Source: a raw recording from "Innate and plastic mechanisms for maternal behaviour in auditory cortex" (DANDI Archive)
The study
The authors image calcium in excitatory or inhibitory neurons of the auditory cortex of female mice while playing pure tones, pup distress calls, or calls morphed to be faster or slower. They ask how much of the cortex's sensitivity to pup calls is innate and how experience with pups and oxytocin shape it.

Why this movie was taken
It is one of many recordings made to compare responses across animals and sounds, and was not chosen for what it shows. Mouse EV122 (C57BL/6) is a virgin female co-housed with a mother and litter; right auditory cortex, in vivo. Two-photon imaging of a calcium indicator (type not recorded) in excitatory neurons; a cell brightens as calcium rises with firing. Pup calls with changed intervals between syllables were played; sound times are not stored, so no brightening can be tied to a particular call. One grey panel, fixed contrast. The clip lasts 58.62 s (230 frames, about 3.9 per second), from raw frames 1241-1474 of 2020. A running mean of 5 frames (1.3 s) and slight smoothing blur brief events; fine flickering grain is photon noise. Motion and bleaching are not corrected. Scale unknown; the picture may be rotated or mirrored.

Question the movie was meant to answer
Do excitatory neurons in a pup-experienced virgin's auditory cortex change their calcium signal while tempo-morphed pup calls are played, and if so which cells and when?

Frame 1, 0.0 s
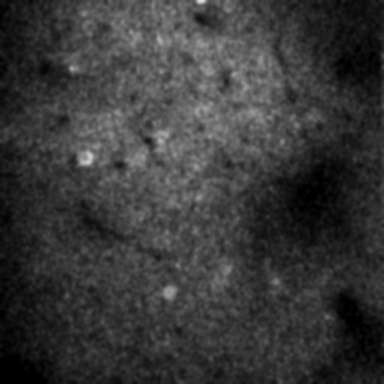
The excitatory neurons of this mouse's auditory cortex sit in a dense felt of axons and dendrites, the neuropil, that carries thalamic and intracortical input. When a neuron fires, voltage-gated channels admit calcium, which binds the indicator and brightens the cell; in other cortical recordings this signal outlasts the spikes by hundreds of milliseconds to seconds. Inhibitory neurons shape which sounds drive firing, but are not labelled here. The experiment asks whether excitatory cells in a virgin with pup experience respond when the spacing of call syllables is altered, a range of tempos that co-housing and oxytocin may have tuned.

At this moment the network looks mostly quiet: diffuse neuropil signal dominates and few cell bodies rise above it. One neuron has a bright ring around a dimmer centre, as expected when indicator fills the cytoplasm but not the nucleus. Another, isolated cell glows evenly throughout, probably from indicator in its nucleus or a section through its cap. A single frame cannot separate high calcium from strong expression in either. Capillaries and larger vessels exclude the indicator and leave unlabelled streaks and spots, while the broad dim areas are probably shadows of surface vessels. Many silent neurons may be hidden in the neuropil.

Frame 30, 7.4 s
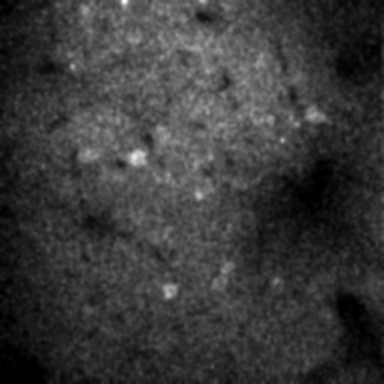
A few excitatory neurons fire in overlapping bouts during the first seconds, while most of the population stays near baseline, so activity is sparse rather than a network-wide burst. The ring-shaped neuron dips, brightens again to a peak near 3.1 s, and has lost about half of that contrast by 5.5 s; its glow at the start was therefore largely calcium, not just strong expression. Its neighbour, barely visible at first, rises sharply by 3.6 s, partly decays, and is bright again at 7.4 s, probably from a second round of spikes. A third neuron, beside the large shadow across the field, rises by 2.3 s, stays raised to about 5 s, sinks back by 6.9 s and is climbing again at 7.4 s. A small body near the upper edge flashes at 2-3 s. Peaks this close could reflect shared input, or chance.

Vessels keep their positions and the fine neuropil pattern is steady, which argues against a focus shift. Several bright points scattered through the upper neuropil, one of them a short beaded process, light up together around 3.3-4.4 s, so they may be branches of one dendritic or axonal arbor. Call-driven and spontaneous firing cannot be separated.

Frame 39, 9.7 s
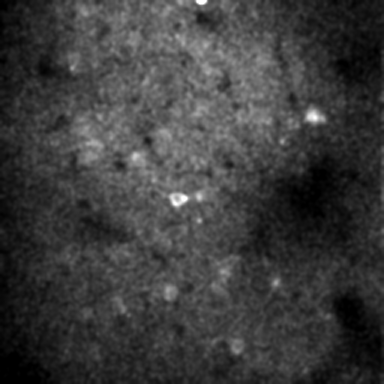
Firing passes to a new set of excitatory neurons, so the activity stays sparse. The neuron brightest at 7.4 s declines steadily over about 2 s, as expected when its spiking slows and pumps clear its calcium. Meanwhile the cell beside the large shadow climbs steeply between 7.7 and 8.2 s, peaks near 9.2 s and is just beginning to fall, probably after a burst or repeated spikes. A basal dendrite seems to extend from its body.

The most abrupt recruit is a neuron near the centre: absent at 9.0 s, a faint ring at 9.2 s, brilliant by 9.7 s. Its tapered outline and dim nucleus suit a pyramidal cell, and the running mean probably stretches an even faster rise. The bright spot next to it dims slightly instead of rising with it, so the two probably have separate sources.

Within about half a second of this recruit, fainter cells start to brighten too: a soma low in the field, one on the far left and one below the diagonal vessel. Shared input would explain the coincidence. Some small vessel profiles sharpen, so a slight depth shift could also help reveal these fainter cells, but a common call cannot be tested.

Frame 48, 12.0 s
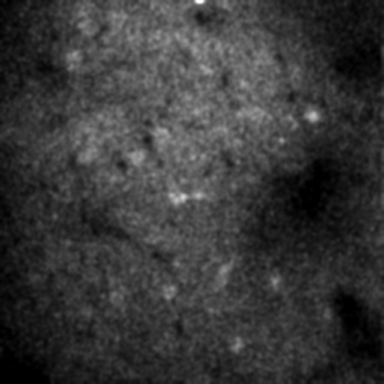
The central neuron completes its calcium transient while a few fainter neurons carry smaller ones, so activity in this plane ebbs. Its signal climbs from 9.7 s to a peak near 10.2-10.5 s, holds fairly high to 10.8 s, then falls to about half by 12.0 s, when it is a patchy remnant. A short burst followed by calcium extrusion and indicator unbinding would give this fast rise and slower fall; local inhibition may have helped end the firing, but is not visible here. The cell beside the large shadow fades more gradually, and its lateral extension is lost by 12.0 s.

A ring-shaped soma low in the field peaks with the central neuron at about 10.5 s and decays more slowly, and a small soma at lower left peaks later, near 11.3 s. The near-coincidence of the first two could reflect shared input.

The central soma loses its tapered outline and a thin process joins it to the neighbouring spot, so a small displacement of the tissue may shape part of the fall. The fine neuropil pattern across the field barely changes, however, so calcium clearance probably explains most of it.

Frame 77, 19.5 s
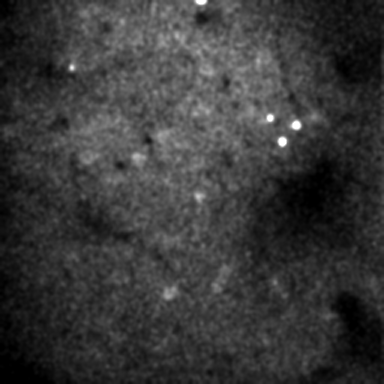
Calcium rises together in three compact profiles beside the large shadow, each smaller than a cell body. They are faint at 13.3 s, saturate the display by 14.6 s, stay strong through 16.9 s, weaken at 18.2 s and brighten again by 19.5 s. This shared timing suggests branches of one pyramidal neuron cut crosswise, probably loaded by back-propagating spikes or dendritic calcium spikes, with a second bout renewing the signal. Three separate co-active processes remain possible. The neuropil around them keeps the same fine pattern throughout, so a depth shift is a weak explanation.

Elsewhere firing stays sparse. The previously active soma beside these profiles stays low while they are bright, so nothing here shows it to be their parent. The spot next to the central neuron peaks near 13.3 s, after that soma has faded, so it probably has a separate source. A lower neuron is brightest near 14.8 s and decays slowly; another soma left of centre shows a brief transient around 15.4 s, within the trio's first bout. By 19.5 s a punctum at the far edge, perhaps a dendrite, lights up again; it was already visible in the opening seconds. Which sound, if any, drove these events is unknown.

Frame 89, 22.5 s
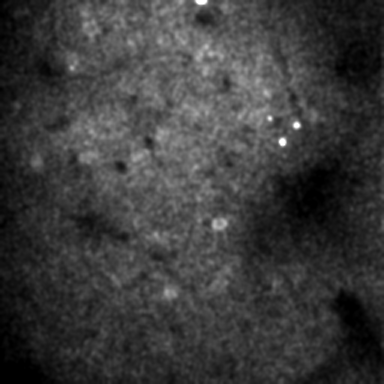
Firing moves through individual excitatory neurons in turn while the dendrite-like trio discharges its calcium. A ring-shaped soma near the upper edge is visible by 20.0 s, strongest around 20.5 s, and back in the neuropil by about 22.0 s, which suits a brief burst. As it fades, a ring-shaped soma below the field centre emerges at 20.5 s, brightens until about 21.5 s and stays high to 22.5 s, so it probably keeps spiking or clears calcium slowly. A dimmer soma near the opposite side from the large shadow joins by 21.5 s.

The three compact profiles dim and shrink together after 21 s, supporting a shared source. The smallest falls soonest, perhaps because a thin dendrite has more membrane pumps per volume, although saturation hides early decline in the others. A small punctum near them flashes from 20.0 to 21.0 s, possibly another dendrite.

Slight changes in vessel outlines leave some depth shift possible, but the somata's staggered rises and falls favour separate activity. Whether calls timed it is unknown.

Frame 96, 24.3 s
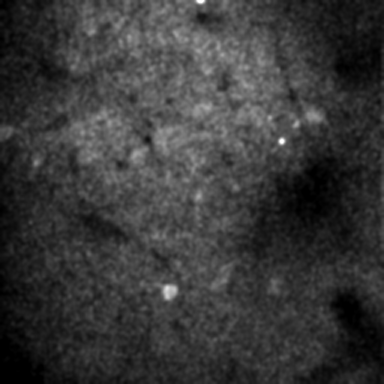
The lower neuron now gains calcium while the ring-shaped soma loses its signal and the compact trio clears unevenly. The lower cell brightens from 22.5 to 24.3 s into a compact, nearly filled body, probably through repeated spiking. A soma beside the trio also rises, mainly after 23.6 s, as the profiles next to it fall, and another cell, cut by the field's edge, climbs steeply from 23.8 s. With three separated cells rising within about a second, shared input is possible.

The ring-shaped soma fades smoothly, reaching half its brightness near 23.4 s and a faint remnant at 24.3 s, as expected when spiking stops and pumps clear its calcium. A thin process extending from the spot beside the central neuron becomes visible near 23.6 s. The fine neuropil pattern stays steady while this happens, so a change of plane is not needed to explain these changes, though a very small one cannot be excluded.

Within the trio, the smallest profile is nearly lost, the next fades steadily, and the third still saturates although it shrinks. This order fits faster clearance from thinner dendrites, but different starting calcium or separate sources could produce it too.

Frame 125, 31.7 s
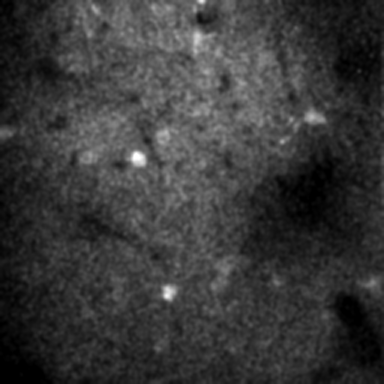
Individual excitatory neurons renew their calcium signals in overlapping bouts. The soma cut by the field's edge peaks near 25.3 s, as does the soma beside the large shadow, and both decline. The lower cell fades from 24.8 to 26.9 s, stays modest at 28.2 s, then brightens strongly by 29.2-30.5 s, probably through a second bout of spikes. A soma beside the small vessels left of centre gives a weak rise near 28 s, dips, then saturates by about 30 s. The shadow-side soma also has a second, modest peak at 29.7 s. Shared input could explain the overlap, but onsets differ and most of the population stays quiet, so chance is also possible. Another soma on the far side of those vessels peaks near 26.9 s and fades to a faint ring.

The last bright trio profile has cleared by about 29-30 s. At 31.7 s a faint, beaded process runs from the direction of the shadow-side soma through two of the trio's sites. That alignment alone does not make this soma the owner: it brightened near 9, 25 and 29.7 s without a new rise in the trio, and was low when the trio was brightest. The trio more probably belongs to another neuron whose body lies outside the plane, and the beads may be a separate process crossing it.

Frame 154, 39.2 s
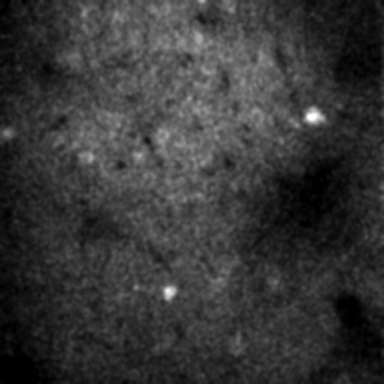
Several excitatory neurons overlap in activity near 33-35 s, then clear calcium at different speeds. The soma on the left of the small vessel holds its signal, while its neighbour jumps from a faint ring to saturation by 33.0 s and has fallen steeply by 34.3 s; the first stays bright until then and fades more slowly to near neuropil level by 39.2 s. The neighbour probably fired one short burst and the first spiked longer. A body near the upper edge is bright from 32 to 34.3 s, so shared input to these three is possible.

The soma beside the large shadow has two similar peaks, near 34.3 and 38.7 s, with a clear dip between. The trio sites stay dark during both, which weakens any link to this soma. The lower cell does not simply hold its calcium: it peaks again near 34.5 and 38.7 s, suggesting renewed bouts before clearance was complete. The central neuron active near 10 s returns weakly as a ring at 36.6-37.9 s, together with a soma low in the field, as it did then. Around 34 s scattered puncta in the upper neuropil flash together in the same arrangement as at 3.6 s, which suggests branches of one arbor. Activity remains sparse.

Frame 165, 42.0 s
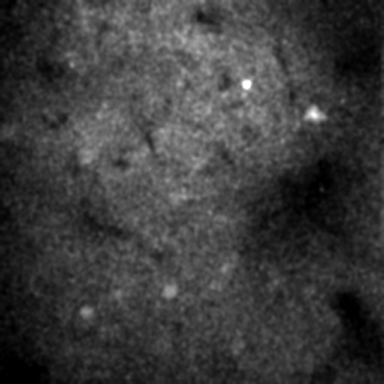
Calcium rises abruptly in a compact profile beside a small vessel in the upper field, while the two previously brightest neurons lose signal. The profile is indistinguishable from neuropil at 40.4 s, a point at 41.0 s and saturated by 41.5-42.0 s. The same site gave a weaker flash near 20.5 s, so it is repeatedly active. Being smaller than the nearby somata, it is probably a thick dendrite cut crosswise, perhaps loaded by back-propagating spikes, though the cap of a soma is possible. A short beaded process nearby lights up at 41.0-41.5 s and is nearly gone by 42.0 s. It is the process that flashed near 3.6 and 34 s, again with other points of the same set, so one arbor probably keeps being reactivated.

The central neuron active at 9.7 s rises more weakly from 40.2 s, peaks around 41.0 s and fades, together with a faint soma low in the field. The lower cell declines steadily, probably as its spiking slows, while a soma to its left emerges from 41.0 s. A small slip of the tissue at 42.0 s may alter some faint rings, but the compact profile had brightened before it. Activity remains sparse, and no call can be assigned to it.

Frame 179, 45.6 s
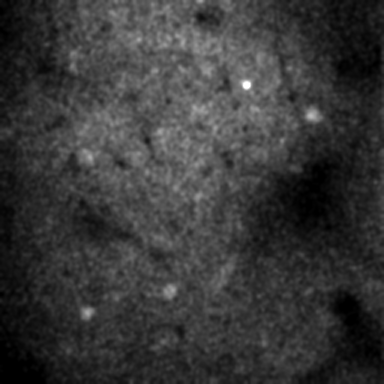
The compact, dendrite-like profile in the upper field probably has two separate calcium events, while the somata around it change slowly. It is still saturated at 42.5 s, drops to a faint point by 43.3-43.8 s, and saturates again from 44.3 to 45.6 s. A first spike-driven load pumped out quickly, as expected in a small process, followed by renewed spiking or local dendritic calcium entry, would fit. It loses half its signal in about 1.5 s, much like the smallest of the trio and faster than the largest.

A thin process could also have slipped out of the plane: the soma beside the large shadow rounds up and a dim process appears near it as the profile fades. Yet that soma is round again at 45.6 s with the profile bright, and a round unlabelled spot lost during the dip does not return, so depth alone is a weak explanation.

The soma near the shadow clears gradually, its spiking probably slowing. The two lower neurons differ: the one to the left keeps gaining signal and is brightest near 45.5 s, probably through renewed spiking, while the other has settled to a low level. The ring-shaped soma that fired near 22 s shows a weaker transient around 42.7 s.

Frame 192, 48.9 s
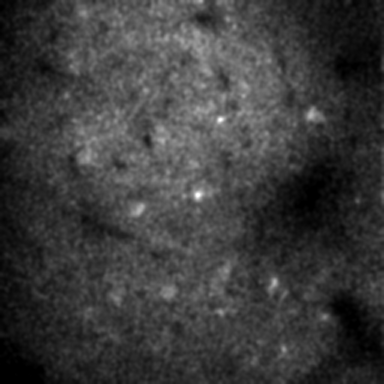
Calcium passes from the dendrite-like profile in the upper field to other processes and cells. That profile stays saturated until 47.1 s, then shrinks and is lost by 48.9 s, so its second event was longer than its first, probably fed by repeated spikes or sustained local entry. The compact spot beside the central neuron, last bright near 13 s, returns: it emerges at 46.1 s, saturates by about 47.1 s and starts to dim after 48.4 s. A soma bordering the diagonal vessel appears at 47.1 s, peaks near 48 s and declines sooner, consistent with a briefer burst. The soma beside the large shadow renews its signal from 47.1 s and also peaks near 48 s. These onsets fall within about a second, so shared input is possible.

From 48.4 s, a punctum in the upper field and several small profiles and a thin process in the lower field brighten, perhaps active dendrites or boutons. A depth shift probably contributes to these late changes: the fine neuropil pattern begins to drift after 47 s, vessel outlines change, the shadow-side soma turns triangular, and the lower-left neuron fades into the neuropil.

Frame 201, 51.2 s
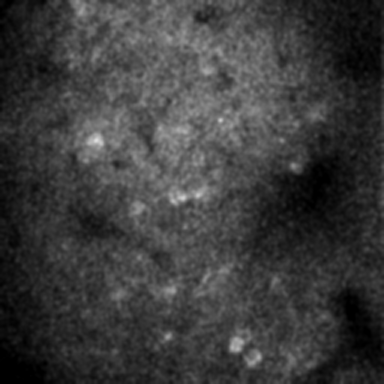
The cortex slips through the imaged plane between 49 and 51.2 s, so cells that appear now cannot be taken as recruited by firing alone. The fine neuropil pattern departs from its earlier form at 49.1 s, recovers most of its likeness near 50.7 s and departs again by 51.2 s, while vessels blur, sharpen and blur in step. Body movement can displace cortex in this way in head-fixed mice [PMC7318612]; whether this mouse moved is not recorded.

Two ring-shaped somata low in the field emerge by 50.4 s and strengthen to 51.2 s, and a soma on the far left grows as the vessels blur again. Calcium may be rising in them, but tilted tissue bringing new cells into focus explains the timing as well. The lower neuron is at its dimmest at 49.1-49.9 s, probably because part of it has left the plane.

The spot beside the central neuron stays bright to 49.7 s. The central neuron's soma then reappears next to it, so the two look like one beaded process at 50.4-51.2 s. Thin paired processes not seen before appear lower in the field from 50.2 s, as expected from a different depth.

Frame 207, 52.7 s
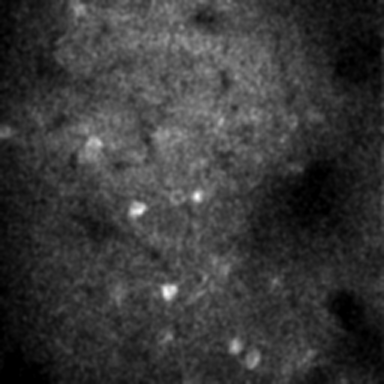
The tissue reaches its greatest displacement near 52.2 s and starts back by 52.7 s, so only some of the brightening in this interval can be read as calcium. Vessels are most blurred and the neuropil pattern least familiar at 52.2 s. The far-left soma is brightest at about 52 s and fades as the tissue returns, and the soma beside the diagonal vessel, active near 48 s, climbs from 51.7 s to near saturation over the same displacement. Both may simply lie nearer the plane now, although a burst in the vessel-side soma is possible.

The lower soma gives a stronger case for firing: it brightens from about 51.7 s and keeps gaining at 52.7 s while the tissue is already returning, reaching more than twice its level at 50.7 s. A soma cut by the field's edge also emerges at 52.7 s.

The apparent beaded structure below the centre separates again into its two parts. The central soma dims to a faint ring with a dim nucleus, while the neighbouring spot brightens from 52.0 s. The pair low in the field stays visible throughout, its signal changing little as the plane moves.

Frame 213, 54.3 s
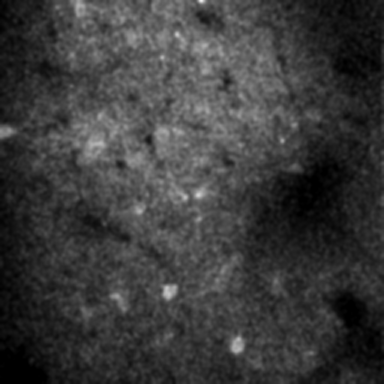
The cortex returns most of the way to its earlier plane by 53.8 s, which helps separate firing from movement. Compared with 50.7 s, when the plane was similarly close, three cells have clearly gained signal: the lower soma is about twice as bright, one of the low-field pair is nearly half as bright again, and the soma at the field's edge has risen about fourfold and is still climbing at 54.3 s. These were probably recruited by spiking. The lower soma is bright until about 53.5 s and then declines only partly, as if it fired for longer or carried more calcium.

The soma beside the diagonal vessel falls from 52.7 s to a small remnant by 54.3 s, and the far-left soma also fades. Both lose signal just as the tissue comes back, so calcium clearance and movement out of the plane cannot be told apart here.

The partner of the brighter low-field neuron dims to near neuropil level; divergent firing or its departure from the plane would each explain this. The thin paired processes seen near 50.5 s appear again at 53.0-53.8 s and then vanish, as expected if the plane passes back through them. Fine puncta also appear among the upper neuropil.

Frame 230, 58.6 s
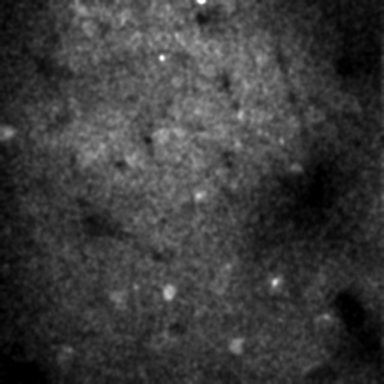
Calcium moves to another small set of excitatory neurons and processes as the vessel-side soma active near 53 s disappears into the neuropil. The compact lower soma settles to a plateau from 54.8 to 56.3 s, then brightens again to a peak near 57.5 s, probably with a new bout of spikes, and partly declines. A ring-shaped soma beside the small vessels is clearest at about 57 s and soon fades, probably after a brief burst. The soma at the field's edge stays bright and fades only slowly.

A punctum in the upper field and a small body below the large shadow grow from about 57 s, are bright by 57.9 s and stay bright. Their shared timing may reflect common input, but could be chance. The punctum is probably a dendrite or bouton, and its steady place favours local calcium entry. Around 56.3-56.8 s the beaded process and scattered points that flashed near 3.6, 34 and 41 s light up together once more, which supports a single, repeatedly active arbor.

The neuropil pattern is steady here, so most of these changes are probably calcium. Over this minute, individual neurons change calcium repeatedly, partly overlapping, without a network-wide burst; without sound times, call-driven and spontaneous firing remain inseparable.

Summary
Excitatory neurons in auditory cortex integrate thalamic and intracortical input while unlabelled inhibitory cells limit their firing. Spikes admit calcium, which brightens the indicator until pumps and buffers clear it. Over 58.6 s activity stayed sparse, with small, partly overlapping groups. A ring-shaped neuron, its neighbour and the soma beside the large shadow peaked within about 3-4 s. A central neuron jumped at 9.7 s as fainter cells rose, and had halved by 12.0 s. Three compact, probably dendritic profiles saturated by 14.6 s, brightened again by 19.5 s and cleared by about 30 s. Two neurons beside a small vessel were co-active near 33 s. The shadow-side soma peaked near 9, 34, 38.7 and 48 s, and the lower cell near 25, 30, 34.5, 38.7, 53 and 57.5 s. An upper-field profile flashed near 20.5 s and had two larger events between 41 and 48.9 s. The imaged plane was steady until about 47 s, then moved strongly at 49-50 and 51.2-53.2 s. No network-wide burst appeared.

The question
The movie answers this partly. Individual excitatory neurons clearly change their calcium signal while the plane is steady: the central neuron at 9.7-12.0 s, the two vessel-side neurons at 30-34.3 s, the shadow-side soma and the lower cell in repeated bouts. After 49 s the lower cell, one low-field neuron and a soma at the field's edge still gained signal once the plane had returned, whereas the far-left soma and the rise by the diagonal vessel near 52 s may be movement. The movie does not show that calls caused any change. In other auditory cortex recordings repeats of one sound recruit differing ensembles [PMC12685297], so scattered timing neither proves nor excludes responses. Without sound times or a silent control, tempo preference, spontaneous firing and the effect of pup experience cannot be judged.

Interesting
The three compact profiles rose and fell together at 13.3-30 s, and did so again in another recording of this same field during unaltered calls. In neither did they follow the nearby shadow-side soma, although a beaded process seems to join them at 31.7 s. In layer 5 of other cortex, proximal and basal dendrites generally follow somatic firing [PMC6664352]. The trio is therefore probably one neuron whose body lies out of the plane. Confidence is moderate; sparse labelling with volumetric imaging would test it.

Scattered points in the upper neuropil, including a beaded process, lit up in the same arrangement at 3.6, 34, 41 and 56.5 s. One dendritic or axonal arbor firing repeatedly is the simplest reading. Confidence is moderate; tracing the arbor would decide.

The lower cell's peaks between 25 and 39 s came 4-5 s apart. Call presentations could pace it, but event onsets across cells show no common rhythm clearly above chance. Confidence is low; recordings with logged sounds and a silent control would test it.

